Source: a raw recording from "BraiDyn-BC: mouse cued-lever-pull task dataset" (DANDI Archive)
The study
25 water-restricted, head-fixed mice were imaged over 15 sessions while learning to pull a lever with the right forelimb within 1 s of a tone and hold it for water. The collection was made to relate cortex-wide activity to movement and behavioural change during learning.

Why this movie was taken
It samples training day 9 (45 of 60 trials rewarded) in awake male VGluT1-Cre::Ai162 mouse VG1-GC#117, 203 days old. GCaMP6s in excitatory neurons reports population calcium, wide-field through intact skull. Olfactory bulbs top, visual cortex bottom, left hemisphere left. Left panel: blue-excited fluorescence, fixed contrast. Right: blue minus violet dF/F against each pixel's 25th percentile in this clip, -5.7% (black) to +28.3% (white); some blood-flow signal remains on vessels. 199 frames, 0-59.4 s, about 0.3 s each (9 raw frames averaged), blurring faster events; no scale. Tones: 3.8 and 52.5 s (missed), 8.9, 29.2 and 58.6 s (successful pulls; water 9.1, 29.3, 58.7 s). Longest pulls: 8.9-11.9, 29.2-31.1, 42.9-44.6 s; many shorter pulls occur outside successful trials, often with licking. Load-sensor movement is highest at 20-22 and 50-52 s, lowest at 2-4, 6-8 and 52-54 s.

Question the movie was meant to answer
Does dorsal cortical activity change around tones, pulls, licking and other movement, and if so where and when?

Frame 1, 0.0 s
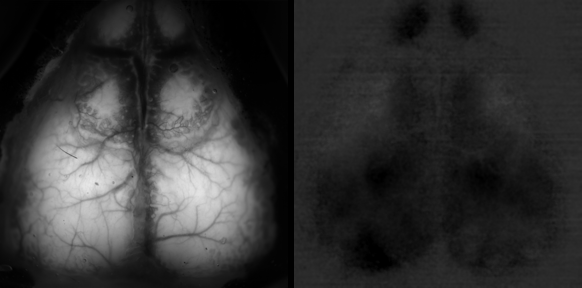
Excitatory cortical neurons are the source of the signal: in this VGluT1-Cre::Ai162 mouse they carry GCaMP6s, which brightens when spiking and synaptic input let calcium into the cell. Each pixel sums many cell bodies and a great deal of neuropil, so the map reports population activity, smoothed by the indicator's slow decay. Through the intact skull both hemispheres are visible, with the olfactory bulbs in front, then frontal motor, somatosensory and, at the back, visual cortex. Pial vessels cross them as dark branches because haemoglobin absorbs light.

In a trained mouse, a tone must be turned into a right forelimb pull, driven largely by left motor cortex through crossed pathways, while licking and posture engage both hemispheres. The session tests which areas follow the tone, the pull, the reward or movement in general.

Right now the cortex is still quiet, although an uncued lever pull with licking is registered from 0.1 s, long before the first tone. Most of it sits near or below its own 25th percentile, lowest in the bulbs, in paired patches probably in limb/trunk somatosensory or adjoining parietal cortex, and in left posterior visual cortex. Lateral frontal cortex is only slightly higher on both sides, possibly the first trace of the movement. The near-symmetry suggests a shared low-activity state, though residual blood-flow signal could contribute.

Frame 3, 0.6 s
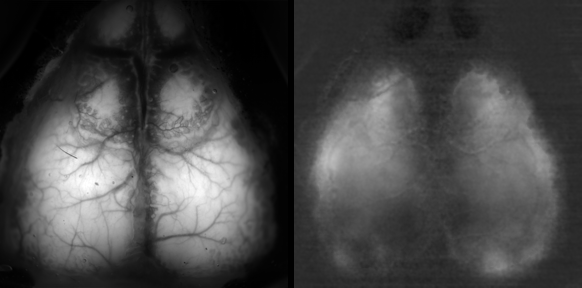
Excitatory populations across both hemispheres switch from quiet to active within about half a second, as the mouse pulls the lever (0.1-0.5 s) and licks (0.1-0.4 s) more than three seconds before the first tone, so a self-initiated action and not this tone is the trigger. Lateral frontal motor cortex and the lateral, probably orofacial, somatosensory strip lead at 0.3 s, reaching about 10%. By 0.6 s they are stronger, and activity has extended back and inward over the limb/trunk patches that were lowest at the start. Posteromedial cortex lags, although small foci rise at the posterior visual margin, stronger on the right.

Motor drive to forelimb and tongue, followed by sensory feedback, fits this spread. The near-symmetry is more than a right forelimb command alone should give; licking and postural adjustment probably recruit both sides, and the two actions overlap too closely to separate. The lateral strip is somewhat stronger on the left. So fast and broad a rise favours calcium over slower blood flow, which still marks some vessels. The bulbs stay low, so the increase is not uniform across the brain.

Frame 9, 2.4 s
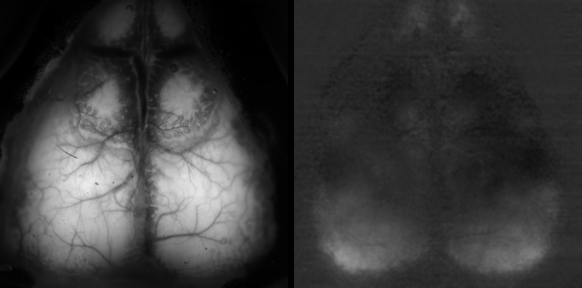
The cortical event around the short pull travels backward and then ends, with visual cortex the last to stay active. Frontal motor cortex fades first, peaking at 0.6 s as lever and tongue contacts end, while activity in the limb/trunk somatosensory region peaks at 0.9-1.2 s, somewhat stronger on the left. By 2.1 s these areas are near baseline, and by 2.4 s frontal and lateral somatosensory cortex are lower still, darkest on the right. A motor command followed by sensory feedback from the body would produce this order. The left bias is in the direction expected for the right forelimb, but it is small beside the shared response. The fall is about as fast as GCaMP6s decay allows, so firing probably dropped sharply, and the quiet fits the load sensor's low movement from 2 s.

Posterolateral visual cortex remains raised on both sides, so it is not simply following movement. The olfactory bulbs rise from 1.5 s, opposite to frontal cortex; changed sniffing input to mitral and tufted cells is possible.

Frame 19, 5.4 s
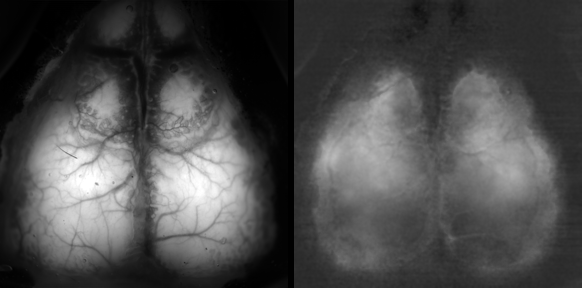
Excitatory cortex rises modestly just before the missed tone, falls into its deepest quiet so far, then activates broadly when a late pull comes after the 1 s response window has closed. Visual cortex loses its late activity by 3.3 s, while the limb/trunk patches dip again. Paired frontal motor foci and lateral somatosensory cortex climb from about 3.3 s and are highest in the 0.3 s that contains the tone at 3.8 s, then decline. Most of this rise precedes the sound, so sound-evoked drive does not explain it; anticipation or a small unrecorded movement is possible.

By 4.5-4.8 s nearly the whole cortex is low, deepest in limb/trunk patches and right visual cortex, which fits no pull being launched in time. A drowsy or disengaged state is possible, but one miss cannot show it.

At 5.1 s the mouse pulls and licks, 1.3 s after the tone, and cortex starts to rise in the same 0.3 s. By 5.4 s motor and somatosensory populations are strongly active on both sides, with posteromedial cortex weaker, as in the first event. This could be a slow answer to the tone or an independent pull. Bright posterior midline vessels show residual blood-flow signal, but the rapid broad rise mostly fits calcium.

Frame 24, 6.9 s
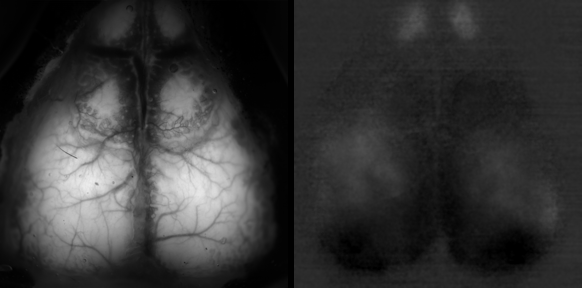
Excitatory cortex peaks at about 5.7 s, just after the lever is released and licking stops, and then shuts down within roughly a second, frontal motor populations again slightly ahead of somatosensory ones. Frontal cortex is near baseline by 6.9 s, while limb/trunk somatosensory patches are still slightly raised on both sides. This repeats the order of the first pull, as expected if motor drive ends before sensory feedback. The fade fits the load sensor's low movement from 6 s.

Visual cortex behaves differently this time: only modestly raised at the peak, it drops below baseline into deep, paired posterolateral troughs by 6.9 s. Its late activity after the first event was therefore not a fixed final step. Reduced firing is likely, because fluorescence itself falls there before any blood-volume correction is applied.

The olfactory bulbs rise from 5.7 s and are strongest at 6.3-6.6 s, again about 0.9 s after the frontal peak. That recurrence suggests coupling through sniffing or arousal. A delayed rise in blood volume would absorb light and darken the bulbs, so it is a poor explanation for their brightening.

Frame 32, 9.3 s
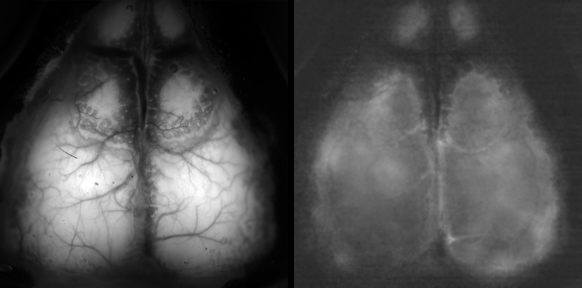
Excitatory cortex passes from selective quiet into broad activation around the rewarded trial. At 7.2-7.8 s most areas are low, matching little movement. Frontal motor and lateral somatosensory populations then rise modestly by 8.1 s, before the tone, while paired limb/trunk patches sink, remaining deepest at 8.4 s with left visual cortex. A successful pull follows, so such troughs need not mean disengagement; stillness before action is a plausible alternative.

By 9.0 s both hemispheres are rising, and by 9.3 s activity is strong. Limb/trunk cortex is equally active on the two sides, and only the lateral strip favours the left, so right forelimb drive does not dominate the map. Tone and pull onset both fall at 8.9 s, lick contacts begin at 9.0 s and water comes at 9.1 s, too close to separate; so near-immediate a pull may have been anticipatory or already under way. Licking and bracing probably add the bilateral component. Bright vessels retain blood-flow signal.

The bulbs dip at 8.1-8.4 s, then rise with cortex, weakening the earlier idea that they consistently follow its peak.

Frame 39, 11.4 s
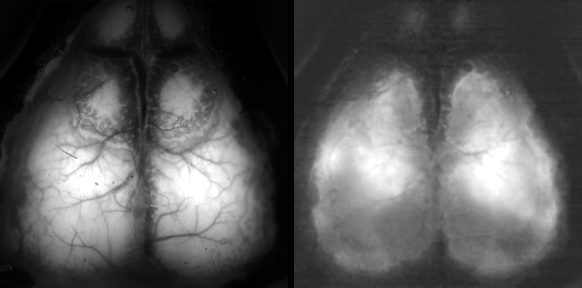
Somatosensory cortex builds up over about two seconds while the lever pull is held and the mouse drinks, in contrast to the earlier bursts, which faded within roughly a second. The left and right limb/trunk patches climb together until 10.5 s, and from 10.8 s the right is the larger, so a crossed right forelimb signal cannot explain the response. Lick contacts continue to 11.1 s, and the load sensor averages 2.5 times the session mean over 10-12 s; bracing or movement of the other limbs therefore probably adds drive, with GCaMP6s accumulating calcium from sustained firing.

Activity also spreads into lateral motor and lateral somatosensory cortex, where a left focus, possibly orofacial or whisker-related, strengthens by 11.4 s. Medial frontal populations rise later and less, while visual cortex, especially right posterolateral, stays comparatively low, so this is not uniform arousal. The bulbs fade by 9.9 s as cortex climbs, so the two are again uncoupled. Vessels now cross the brightest cortex as dark lines, supporting a parenchymal calcium source.

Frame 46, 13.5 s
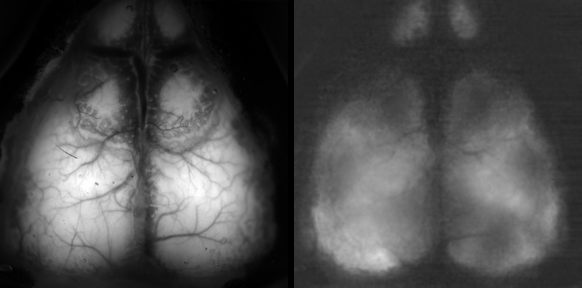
Excitatory cortex peaks at 11.7 s and then winds down as the lever hold ends at 11.9 s. Frontal motor populations drop first again, falling to half by about 12.5 s, while limb/trunk somatosensory cortex falls to half only by about 13.5 s and is then still raised about equally on both sides. Release of the lever would remove motor drive and then limb feedback. Licking had already stopped at 11.1 s, so the slower tail than after the earlier bursts needs another source: brief lever contact at 12.6 s, postural adjustment and GCaMP6s decay probably all contribute.

Left posterior visual cortex does the opposite: it brightens from 11.7 s and stays active through 13.5 s, spreading along the lateral margin, while right posterolateral visual cortex declines. Earlier late visual activity was bilateral, so this one-sidedness argues against a purely global arousal change. Right-field visual input, an eye movement or spontaneous activity could explain it.

The bulbs rise from 12.0 s as cortex falls, again resembling the first two events, though the 9.3 s rise shows the relationship is not fixed.

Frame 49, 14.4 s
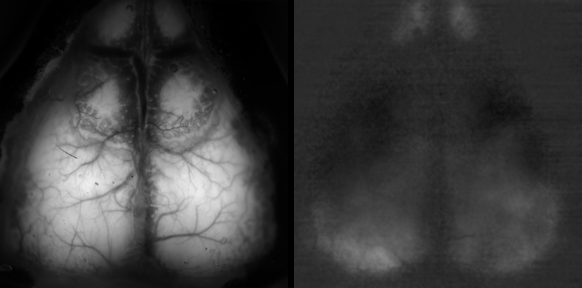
Excitatory cortex now finishes shutting down about 2.5 s after the lever hold ended, again from front to back. Frontal motor and lateral, probably orofacial, somatosensory populations lead, reaching baseline or below by 14.1 s and clearly below it by 14.4 s, lowest in right lateral frontal cortex. Limb/trunk cortex follows, near baseline by 14.4 s with only a faint rise remaining. Licking ended three seconds earlier, and only brief lever contacts occur at 13.7 and 14.0 s, so fading postural movement and calcium decay are the likelier reasons for the late end.

This pattern resembles 2.4 s, with frontal and lateral troughs and some visual activity left, and differs from the quiet before the rewarded tone, when limb/trunk patches were lowest. Low cortical activity therefore takes more than one form.

Left posterior visual cortex fades but remains the most active cortical area. The right visual trough evens out mainly because its surroundings fall, so it need not reflect renewed firing. The bulbs weaken but stay raised.

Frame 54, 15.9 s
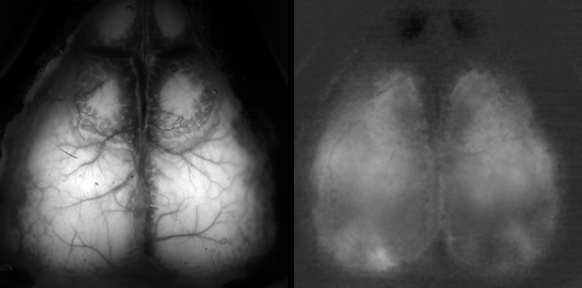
Excitatory cortex passes through its deepest quiet since the rewarded trial, then ignites on both sides as the mouse pulls and licks with no tone to prompt it. The trough itself moves: frontal and lateral populations recover toward baseline by 15.0 s, while paired limb/trunk patches sink, the left deeper, so the two forms of quiet can be successive phases of one shutdown. Right posterolateral visual cortex then dips at 15.3 s, beside a slightly raised strip of medial visual cortex.

The uncued pull runs from 15.6 to 16.1 s with lick contacts from 15.7 s, and nearly all dorsal cortex rises in the first 0.3 s of it. By 15.9 s limb/trunk and lateral somatosensory populations are strongest, with lateral frontal cortex active and medial frontal cortex lagging; frontal cortex does not lead here. The near-symmetry argues against a right forelimb command alone. Midline vessels light up at 15.6 s, so a change in venous blood probably contributes to that frame.

A left posterior visual focus re-emerges where activity lingered earlier. The bulbs fall below baseline by 15.0 s, before the cortical rise, and stay low.

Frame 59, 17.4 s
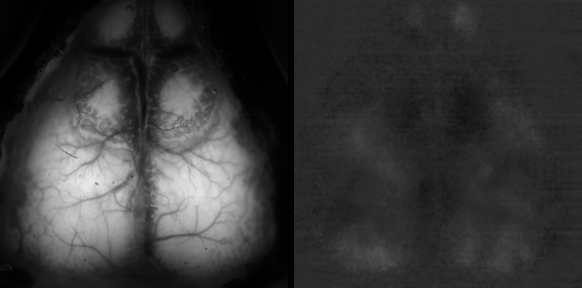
Excitatory cortex completes another short burst with an uncued pull and licking that both end at 16.1 s, peaking at about 16.2 s in limb/trunk somatosensory and frontal motor populations on both sides, then shutting down mostly between 16.8 and 17.4 s. With no tone or water here, the burst shows that much of the rewarded-trial map can be recruited by pulling and licking alone. The pull lasts only half a second, and the briefer activation fits its quicker end, compared with the slow tail after the three-second hold.

The shutdown again runs from front to back. Frontal populations weaken after 16.5 s, while lateral somatosensory cortex stays stronger, and faint limb/trunk bands outlast them at 17.1 s. The trough at 17.4 s is deepest in medial frontal motor cortex, more on the right, not laterally as at 14.4 s, so which frontal populations fall lowest varies.

The left posterior visual focus peaks with the burst and fades, leaving weak activity in both visual cortices. The bulbs rise from 16.5 s as cortex leaves its peak, stronger on the right, favouring recurrent coupling through sniffing or arousal.

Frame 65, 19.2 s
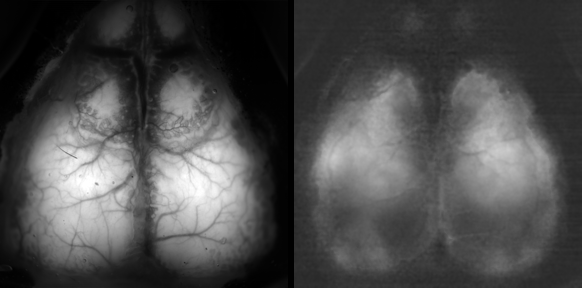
Excitatory cortex completes its shutdown and fires up again within about a second as the mouse starts another uncued pull. By 18.0 s nearly the whole dorsal cortex is low. The trough then moves backward as before: frontal populations recover first, while posterolateral visual cortex sinks at 18.3 s, deepest and longest on the right.

The lever moves from 18.7 s and lick contacts follow from 18.9 s. Somatosensory cortex begins to rise in the frame that contains the pull onset, and by 18.9-19.2 s limb/trunk, lateral somatosensory and lateral frontal populations are strongly active on both sides, with medial frontal cortex lagging. Rising limb/trunk activity before the first lick contact points to the limb and body movement itself as one source, with licking adding to it.

Midline vessels brighten at 18.6 s, ahead of most cortex, are strongest at 18.9 s and largely fade by 19.2 s, as at the 15.6 s onset. So brief a signal suggests a venous shift as the body tenses. The bulbs rise weakly with cortex, again breaking the lagging pattern.

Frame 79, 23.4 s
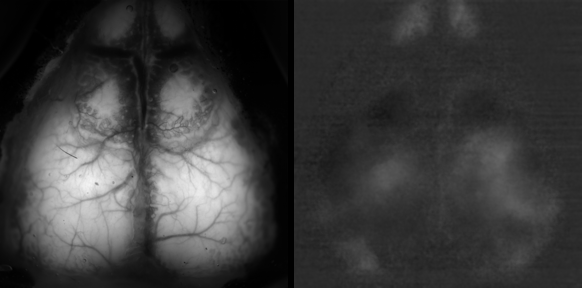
Excitatory cortex sustains its response through the heavy movement at 20-22 s, but the active population narrows from a frontal-somatosensory network to mainly limb/trunk somatosensory cortex. Both hemispheres peak around 19.8 s. Pull and licking end at 19.4-19.5 s, and frontal motor cortex then drops sharply by 20.7 s, while limb/trunk populations stay strongly active through 21.9 s and remain well raised at 22.8 s. Continuing feedback from limbs and trunk, probably during a struggle or postural shift, would explain this, since no lick is registered after 19.4 s and the lever moves only briefly at 22.5 s. Frontal decline here therefore marks the end of pulling and licking, while other body movement goes on without high frontal activity.

On the right, activity extends as an oblique band toward the posterolateral margin, possibly recruiting whisker or neighbouring cortex. Between 22.8 and 23.4 s somatosensory firing probably falls abruptly, leaving faint patches, paired frontal troughs and a left posterior visual focus.

The bulbs strengthen as frontal cortex fades and stay raised throughout, so they need not await the whole cortical shutdown; altered sniffing is possible.

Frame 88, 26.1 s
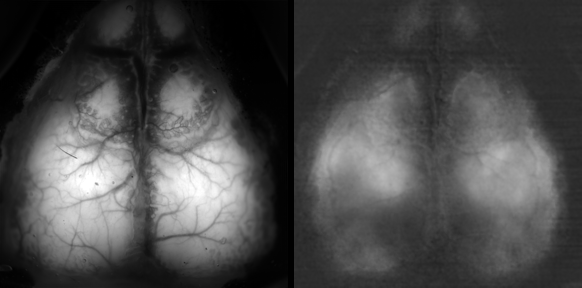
Excitatory cortex falls into its familiar pre-burst quiet and then reignites with an uncued pull and licking at 25.1 s. Limb/trunk somatosensory populations go from mildly active at 23.4 s to paired troughs by 24.0 s, deepest at 24.3-24.6 s, while frontal cortex recovers to baseline or slightly above. The troughs fall largely where activity had just lingered, so withdrawal of sensory drive is probable, perhaps with local post-activity suppression. Lingering blood absorption is a poor explanation, because the blood-sensitive violet reference brightens as the dip forms. The left posterior visual focus persists through this quiet as the right dips, so it does not need widespread cortical activation.

At 25.2 s midline vessels brighten as cortex starts to rise, as at the earlier pull onsets, so body movement probably shifts venous blood. By 25.8 s, just after lever and lick contacts end, frontal and lateral somatosensory populations are strongly active on both sides. By 26.1 s frontal cortex weakens while limb/trunk cortex brightens on both sides, consistent with motor drive followed by feedback.

The bulbs swing below baseline at 24.3-25.2 s, then rise as frontal cortex declines.

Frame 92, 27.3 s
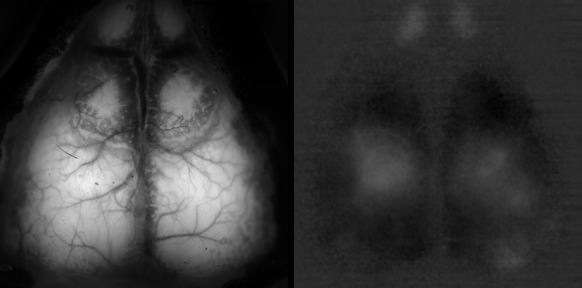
Excitatory cortex ends this short burst in its usual front-to-back order, leaving limb/trunk somatosensory populations as the last active network. These peak at about 26.4 s and stay strong at 26.7 s, when frontal cortex is already only faintly raised. By 27.3 s paired frontal troughs have formed, deeper on the right, and lateral somatosensory cortex has also fallen. Feedback from limbs or trunk outlasting motor initiation remains probable, though the order alone cannot exclude a spontaneous wave.

As activity narrows, the left keeps one compact patch while the right resolves into an oblique band with an anteromedial and a posterolateral focus. This band resembles the one seen during heavy movement, so it probably reflects fixed body-map or neighbouring parietal areas, driven unequally by the two sides of the body.

The left posterior visual focus fades by 27.0 s while a right one survives, so lingering visual activity is not tied to the left hemisphere. The bulbs peak near 26.7 s, as cortex declines, then weaken.

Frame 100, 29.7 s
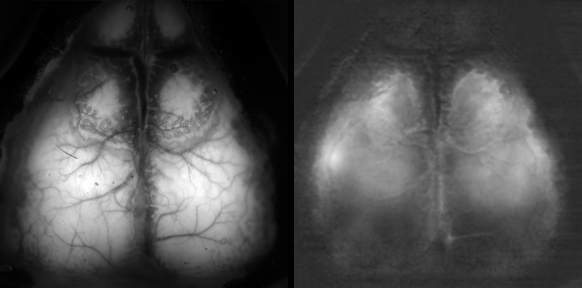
Excitatory cortex moves from its familiar quiet into a second rewarded-trial response. Firing probably falls across most areas by 27.6 s, and by 28.5-28.8 s the limb/trunk troughs are back, with left cortex just in front of them very slightly raised. Similar troughs preceded the first rewarded tone, so stillness before action remains plausible, but they also precede untoned bursts and are not specific preparation.

Tone, pull and first lick contact coincide at 29.2 s and water follows at 29.3 s, so their effects cannot be separated. At 29.4 s limb/trunk and lateral somatosensory populations already exceed frontal ones; by 29.7 s lateral frontal motor cortex has overtaken limb/trunk cortex. Motor-then-feedback order is therefore not evident at this sampling. Limb/trunk activity is nearly symmetrical, as in the first rewarded trial, while a left lateral focus, probably orofacial or whisker-related, becomes brightest. Ongoing licking is a likely contributor.

Visual cortex stays comparatively low. Bright vessel lines suggest slight brain motion or blood flow during movement. The bulbs recover from their 28.5-28.8 s dip only toward baseline.

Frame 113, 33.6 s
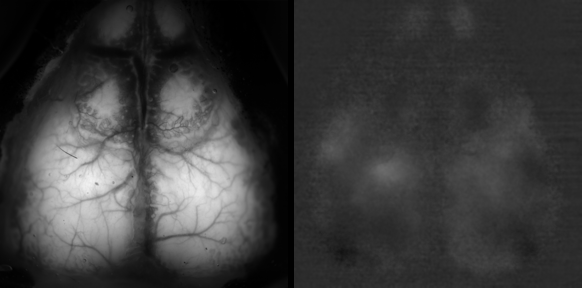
Excitatory cortex shifts from a frontal-somatosensory network to limb/trunk somatosensory cortex while the lever is still held. Frontal and lateral populations peak at 30.0 s and remain strong at 30.3 s, but frontal activity has halved to about 12% by 30.9 s, before the pull and licking both end at 31.1 s. Holding and drinking therefore do not require peak frontal activity. Frontal cortex then stays at about 10% until 32.7 s.

Limb/trunk cortex stays strong after release, with the right brighter at 31.8 s, as late in the first trial. No licks are registered after 31.1 s and the lever moves only briefly at 32.4 s, but body movement is high over 30-32 s, so bracing or movement of other limbs probably continues; calcium decay alone would not explain the late right increase. Firing then falls sharply after 33.0 s, leaving a compact left patch at 33.6 s.

Posterolateral visual cortex forms paired troughs by 30.9 s beside active somatosensory cortex. Fluorescence there hardly falls before blood-volume correction, so the troughs need not mean local suppression. A right posterior visual focus appears by 31.8 s, whereas the left was active after the first reward, so neither side is a fixed reward response. The bulbs rise as frontal cortex declines, then weaken.

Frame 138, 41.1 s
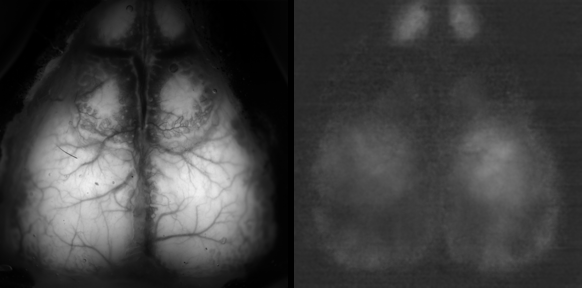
Excitatory cortex goes through two more broad bursts separated by deep quiet, each with an uncued pull and licking (35.0-35.7 and 39.4-40.0 s), so the same network is again recruited without tone or water. By 34.5 s most populations are near baseline. At 36.0 s frontal, lateral and limb/trunk somatosensory populations are active on both sides, with left limb/trunk cortex strongest. By 37.2 s left frontal activity has nearly gone and right limb/trunk cortex leads. That late right bias followed both rewarded pulls; seeing it here makes it unlikely to be specific to reward or long holding, and suggests unequal feedback from the two sides of the body.

At 38.7 s limb/trunk cortex is deeply low. The right trough runs obliquely toward the posterolateral margin, roughly where its active band lay, supporting withdrawal of drive or local suppression there. Frontal and lateral populations dominate the second burst at 39.9 s; by 41.1 s, a second after release, they have faded and limb/trunk cortex remains, again stronger on the right.

The bulbs are raised at 36.0-37.2 s, dip at 38.7 s and strengthen again by 41.1 s, so they follow the burst cycle, brightest as frontal cortex fades.

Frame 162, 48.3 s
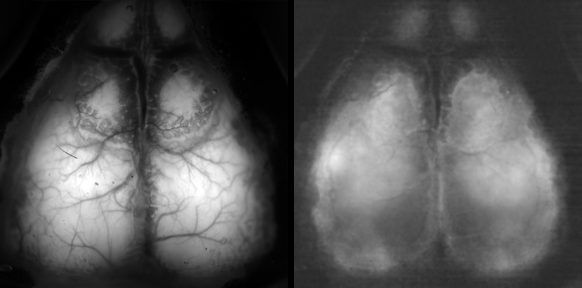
Excitatory cortex now shows its clearest sign of crossed forelimb control, during a long pull (42.9-44.6 s) made without tone or reward but with licking at its start (42.9-43.2 s). Most populations are deeply quiet at 42.3 s, with paired troughs in limb/trunk and posterolateral visual cortex. Frontal and lateral populations then rise first, at 42.6-42.9 s, while limb/trunk cortex is still at or below baseline. At 43.5 s, 0.6 s into the pull, a compact left frontal motor focus reaches 16% against 9% on the right, as expected for right forelimb drive. A left lateral somatosensory focus, probably orofacial or whisker-related, is also strong.

By 44.7 s, just after release, frontal activity has faded while limb/trunk cortex is strong on both sides, the left slightly brighter. Late right bias is therefore not a regular result of pulling, and tone and water are not needed for this frontal-to-somatosensory sequence. The bulbs again peak as frontal cortex fades.

Quiet follows through 47.1 s, then a broader burst at 48.3 s with another uncued pull and licking (47.5-48.4 s). Frontal activity is now only slightly left-biased, so the same right forelimb action need not produce a strong crossed asymmetry. The left lateral focus returns with the licking.

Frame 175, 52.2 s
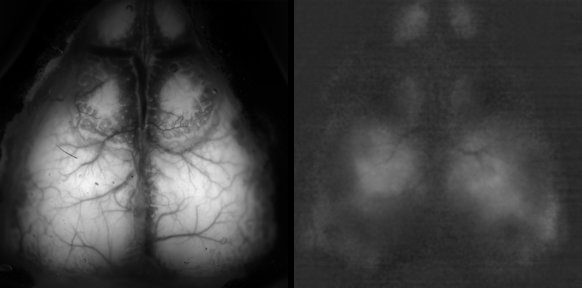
Limb/trunk somatosensory cortex again carries the response through heavy movement, repeating the pattern seen at 20-22 s and strengthening its link to body movement. Frontal motor and lateral somatosensory populations fall steeply between 48.3 and 49.5 s, as licking (to 48.1 s) and pulling (to 48.4 s, with a brief contact at 48.8 s) end and before the load sensor's 50-52 s peak. Limb/trunk cortex stays strongly active through 51.6 s with no lever or lick contact, so ongoing sensory feedback from limbs and posture is more likely than GCaMP6s decay alone. Frontal cortex is not wholly silent: faint paired medial foci persist.

The stronger patch shifts from right at 48.9 s to left by 49.8-50.4 s, and at 51.3-51.6 s the left patch expands forward and laterally, probably as feedback recruits neighbouring body-map areas such as forelimb. The right keeps its oblique band, with a separate posterolateral margin focus of uncertain identity. Posterior visual foci fade during this sustained activity, so they do not simply track movement.

By 52.2 s limb/trunk activity has dropped sharply on both sides, matching the onset of low movement just before the tone. The bulbs remain raised throughout.

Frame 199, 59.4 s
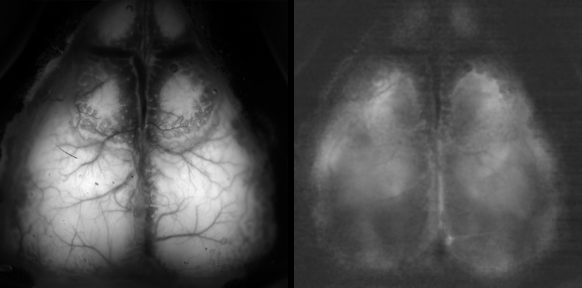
Excitatory cortex misses one tone as it falls into deep quiet, activates with a late uncued pull, then responds strongly around a successful one. At 53.4 s, 0.9 s after the missed tone, limb/trunk, lateral somatosensory and right visual populations are in deep troughs, while medial frontal cortex stays near baseline. As in the first miss, a broad burst comes only after the response window: licking starts at 54.3 s and the pull at 54.4 s, 1.9 s after the tone, and cortex rises in the same frame. The tone came as activity was collapsing after heavy movement, so the mouse was possibly unready, though two misses cannot establish that.

Frontal activity fades by 56.4 s as the bulbs brighten, and oblique limb/trunk bands outlast it on both sides by 57.3 s, so this shape is not peculiar to the right. A shallower quiet at 58.2 s precedes the successful tone and pull.

With the pull and licking at 58.6 s, frontal cortex rises slightly ahead of limb/trunk cortex. At 59.4 s it is strong bilaterally and the left lateral strip is bright, probably combining pulling with licking. Across the clip, movement explains cortical activity better than tone or reward alone, whose contributions remain inseparable here.

